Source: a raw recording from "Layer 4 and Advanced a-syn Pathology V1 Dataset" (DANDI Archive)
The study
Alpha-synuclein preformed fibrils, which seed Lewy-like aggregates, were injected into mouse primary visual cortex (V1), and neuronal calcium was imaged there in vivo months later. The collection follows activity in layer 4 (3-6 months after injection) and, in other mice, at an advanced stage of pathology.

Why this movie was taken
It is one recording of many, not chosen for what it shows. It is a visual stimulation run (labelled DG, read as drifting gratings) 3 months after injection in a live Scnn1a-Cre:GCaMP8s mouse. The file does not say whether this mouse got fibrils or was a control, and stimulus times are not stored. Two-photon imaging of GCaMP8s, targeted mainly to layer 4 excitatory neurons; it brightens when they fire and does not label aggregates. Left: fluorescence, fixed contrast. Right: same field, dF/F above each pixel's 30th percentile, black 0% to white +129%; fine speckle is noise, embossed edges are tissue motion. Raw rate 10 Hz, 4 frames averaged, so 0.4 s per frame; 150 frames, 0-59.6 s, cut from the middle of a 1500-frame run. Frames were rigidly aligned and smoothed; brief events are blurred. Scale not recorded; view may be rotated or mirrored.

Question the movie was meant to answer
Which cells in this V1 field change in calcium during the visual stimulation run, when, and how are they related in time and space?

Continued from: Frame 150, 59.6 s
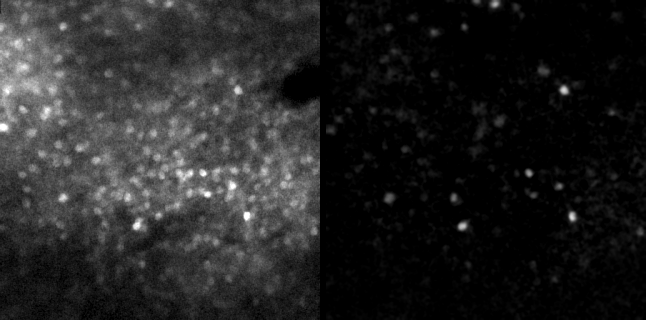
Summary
In mouse V1, thalamic and local cortical input drives neurons to spike; calcium enters, and GCaMP8s reports it. Here, scattered ensembles took turns, and some came back. The widest activity came in the first 12 s: a core in and near the dense band stayed active until about 11 s, while other neurons joined and left. Movement displaced somata at about 12-13.6 s; the core was lost by 20 s, although the tissue was crisp again by 14.0 s. Four separated neurons rose strongly together by 18.8 s and dropped out one by one between 23.6 and 28.8 s. After a lull at 26.4 s, a second broad ensemble formed between 27.6 and 32.8 s, then waned from about 35 s. After a further lull at 38 s, members of the 17-24 s group fired again; part of the 28-34 s group returned at 46-53 s, and after a lull at 55 s some of the 17-24 s group joined the closing set from 57.2 s. The signal between somata rose and fell across the tissue, mostly with somata in focus, so it is probably collective neuropil activity; movement clearly shaped it only in brief episodes, chiefly near 12-13.6, 22.8, 24.4-25.2, 34.4-36.8, 40.4 and 43.6-44.0 s.

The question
Partly. The movie shows which neurons change and when: the central cluster's dominant cell and the touching pair near the presumed vessel (through 11.2 s), four scattered neurons (18.8-22.8 s), a broad set (28.8-34.0 s), a short file across the band (48.4-50.0 s), and the closing set (57.2-59.6 s). Members are mostly far apart, often start within about a second of each other, and stop individually; some neighbours share activity, but others alternate. The same cells recur together: eight of the nine neurons most clearly active at 38.8-41.2 s also fired at 17-24 s, where chance predicts fewer than two. No travelling wave is established. Without stimulus times, the movie cannot show that gratings caused these changes, nor give orientation preference, and a spontaneous run of the same mouse two months later also shows turnover, some recurrence and tissue-wide fluctuations of similar size. It also says nothing about alpha-synuclein effects, since treatment is unknown and aggregates are unlabelled.

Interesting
1. Ensembles return after roughly 18-20 s: the 18.8 s group partly at about 39-40 s and again from 57.6 s, the 28.8 s group partly at about 47 s. This could mean a repeated grating, or an internally wired assembly; ensembles occur in both spontaneous and evoked cortical activity (PMC9197391). Confidence is high that cells recur together, low for a fixed period or cause, because one minute holds few repeats and another visual run of this mouse showed no clear recurrence. Test: align the full run with stimulus logs and compare it with grey-screen recordings.

2. Close neighbours can behave oppositely: one fades as the other rises at 7-11 s, and again in the touching band pair at 52.0-52.8 s. This could mean different tuning or local inhibition. Confidence is moderate for the timing, low for the mechanism. Test: measure tuning and noise correlations after neuropil correction, then silence inhibitory cells.

3. Tissue-wide rises, as at 48.0 s, leave dark spots where resting neurons stay near baseline while their surroundings brighten. Of the 30 frames with the highest signal, 26 kept full soma contrast, so defocus is not the usual cause. Neuropil in V1 is known to respond to gratings and to fluctuate coherently over at least 200 micrometres (PMC5519560). The strongest rise, at 11.2 s, came just before a large movement, so arousal or running may drive some of them; that is a guess from one case. Test: record pupil and running, with a calcium-insensitive reference channel.

